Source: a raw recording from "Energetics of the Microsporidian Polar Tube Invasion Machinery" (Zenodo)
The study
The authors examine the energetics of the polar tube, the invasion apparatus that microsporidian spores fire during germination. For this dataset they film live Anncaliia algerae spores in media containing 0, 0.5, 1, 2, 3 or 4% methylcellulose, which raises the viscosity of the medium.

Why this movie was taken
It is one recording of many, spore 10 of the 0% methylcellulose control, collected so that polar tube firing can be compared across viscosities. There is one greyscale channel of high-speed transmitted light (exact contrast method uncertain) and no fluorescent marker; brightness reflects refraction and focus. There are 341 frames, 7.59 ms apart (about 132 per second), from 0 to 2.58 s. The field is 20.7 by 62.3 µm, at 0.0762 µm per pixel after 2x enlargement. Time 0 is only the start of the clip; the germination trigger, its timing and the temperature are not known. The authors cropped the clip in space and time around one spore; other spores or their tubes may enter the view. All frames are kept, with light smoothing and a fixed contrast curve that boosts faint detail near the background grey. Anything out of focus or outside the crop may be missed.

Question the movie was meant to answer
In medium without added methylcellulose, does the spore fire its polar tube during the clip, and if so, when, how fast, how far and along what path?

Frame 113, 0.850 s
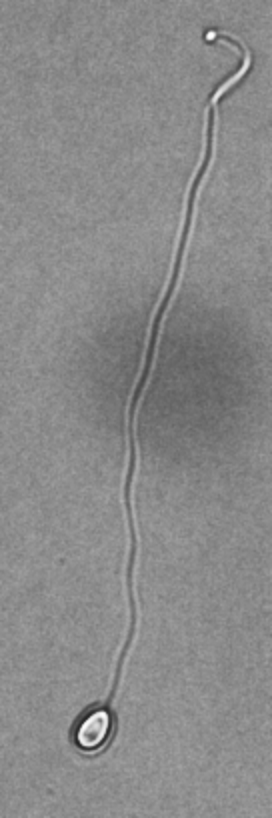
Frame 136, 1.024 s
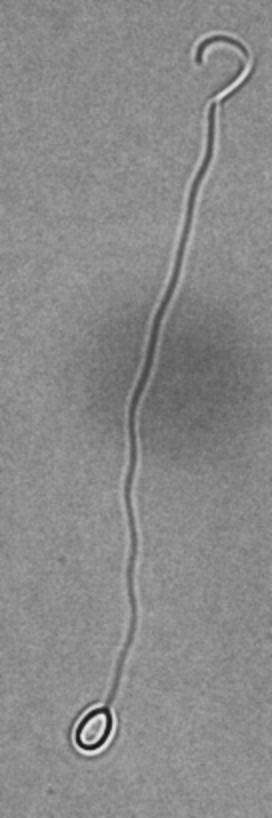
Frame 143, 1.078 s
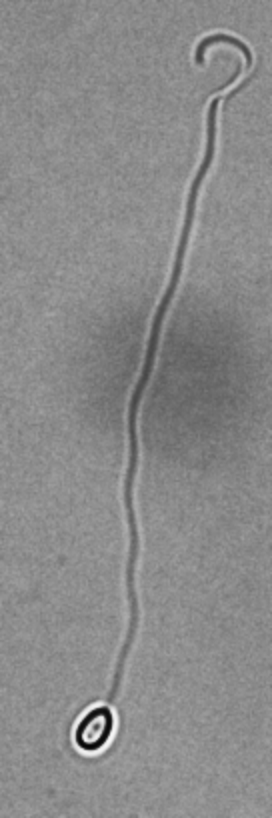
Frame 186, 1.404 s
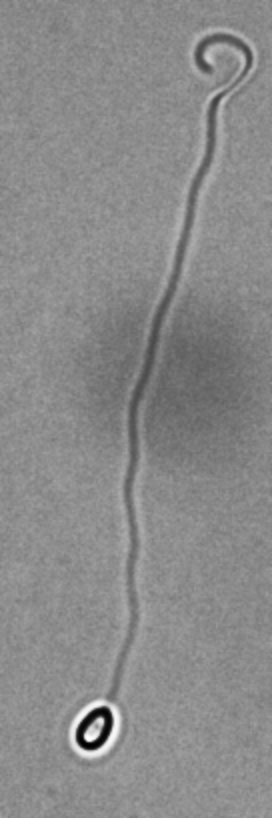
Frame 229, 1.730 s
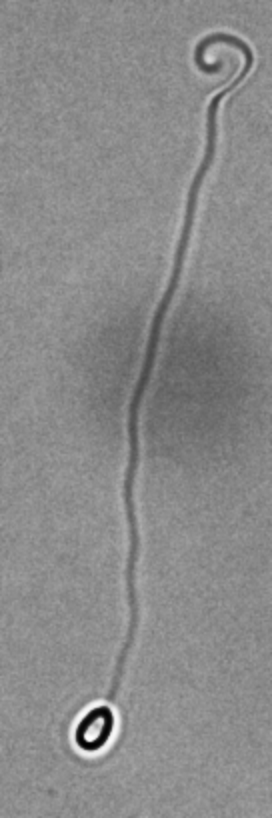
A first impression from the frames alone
Release follows a long pause with steady slow creep, and begins just after the curl closes on itself. Seen: after firing at up to 180-190 µm/s, the tip creeps inward along the curl at about 3 µm/s through successive intervals, with no clear slowing. The curl closes against the outer turn near 2.16 s and the dense body appears there by 2.18 s. Simple decay of stored pressure should make the creep slow down. Inference: the creep may be eversion of a last short stretch of tube at a nearly constant load, with the end opening only when eversion is complete. Alternatively, contact of the tip with the outer turn may help it open or tear. One event cannot separate coincidence from cause, and a hidden end moving into focus could mimic the creep.

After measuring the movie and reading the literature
Firing tube keeps creeping until cargo appears
In four of four filmed parasite spores whose cargo release could be seen, the injection tube's tip kept advancing by a few micrometres per second after its explosive firing until within a frame or two of release, while a fifth spore that had not released nearly stalled.

A microsporidian spore fires a tube that turns inside out as it grows, then passes cargo out of its far end. Work on Anncaliia algerae divides this into fast elongation, a static phase of constant length, and cargo emergence. The first reader saw a hooked tip that crept inward for over a second, with release just after the curl closed. What cannot be tested here comes first: no label shows uneverted wall, and neither load nor opening was manipulated.

The creep is real in this movie. Along the finished curl one dark front advances from 6.3 to 10.0 µm over frames 119-286 while the curl behind stays in place. The mean is 2.6-2.7 µm/s, against about 150-165 in firing. After an early slowing, perhaps partly projection, no net slowing is detectable over frames 140-286, but short windows vary between 1.5 and 3.9 µm/s.

The curl overlaps its outer turn at frames 284-286 and the body appears at frame 288. Other movies make this coincidence. Spores 3, 8 and 11 release from free tips, and spore 13's curl lies against itself for about 45 frames without release.

What repeats is advance until within 1-2 frames of release: 4 of 4 spores with a visible release, three at 0% and one at 1% methylcellulose. Rates are a few µm/s but not shared or constant; spore 3 accelerates, and spore 8 is out of focus and poorly measured. One spore speaks against a general rule: spore 13 falls below 1 µm/s and almost stops, with no release before the clip ends. It may have stalled, or may release later; the authors' temporal crop hides which. Spore 4 cannot be scored.

Projection of a three-dimensional hook can distort every rate and could produce part of the apparent growth, most seriously in spore 8. It is unlikely to produce the single front in spore 10 or the ordered bends in spores 3 and 11. Averaging did not create the front, which is visible in single frames. Clips cropped to complete firings may favour spores that keep moving.

The best reading is slow eversion of the last segment, with opening when it ends; tip addition at a closed end would look alike. The nearest paper, PMC7526891, calls this phase static; what is left as new is a slow extension lasting until release in these four spores. No passage read reports it, but figures, videos and older literature were not seen. A wall label imaged with cargo would decide the mechanism.

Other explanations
1. Contact with the outer turn opens or tears the end: about 3%. Against: 3 of 4 releases have free tips, and spore 13's curl lies against its outer turn from about frame 130 with no release by frame 176. Overlap in projection need not be contact.
2. A hidden, already extended end comes into focus or tilts into plane: about 7%. For: hooks are three-dimensional; spore 8's hook is out of focus, changes shape, and its trackers jumped between focus bands. Against: one continuous front in spore 10, and new bends added in order in spores 3 and 11.
3. Wall material added or unfolded at a closed tip, or stretching by arriving cargo: about 30%. For: cargo is thought to be in transit in this phase. Against uniform stretch: the curl behind the front stays in place in spore 10. Addition at the tip is not excluded.
4. Simple decaying pressure: not needed for frames 140-286 of spore 10, but spore 13's slowing and the early deceleration in spore 10 fit it. Constant speed does not prove constant load, since resistance can change too.

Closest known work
Nearest: PMC7526891 (opened, passages): same species; phase 2 lasts 790 ± 360 ms and is 'static at its maximum length'; hook at the distal end noted; 90% extension at 830 ms; length fitted with a sigmoid. Same: pause, hook, then cargo. Left as new: continued advance of about 3-6 µm/s up to release in 4 of 4 spores, adding several percent of length in spore 10. Spore 13 agrees better with the published stasis.
PMC10942582 (opened, passages): eversion, and expulsion tied to near-complete extension; no terminal creep found.
PMC10381864 (opened, passages): review giving the hypothesis that a closed end and its delayed opening explain the nuclear pause; no tip motion in the passages read.
PMC10931468 (opened, passages): V. necatrix, 'stasis during sporoplasm passage'.
PMC10229552 (abstract only): PTP3 absent from the end-terminal part of the A. algerae tube; no kinetics.

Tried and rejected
Contact as trigger: rejected (3 free-tip releases, spore 13). Exponential slowing in spore 10, frames 140-286: no better than a line. Duplicated frames or focus as the whole cause: rejected. Constant rate across spores: rejected; spore 3 accelerates (about 7 µm/s²) though one threshold has a flat quarter (-0.07 µm/s), and spore 13 stalls. Spore 8 trackers gave a false plateau near 3 µm before frame 140; images show the hook lengthening and bending then, and dark area rises from 201 to 282 px, levelling at frames 135-145, so no early rate is claimed. First spore 11 tracker stuck on a bright segment and was replaced. A check failed on a script error; rerun as a check.

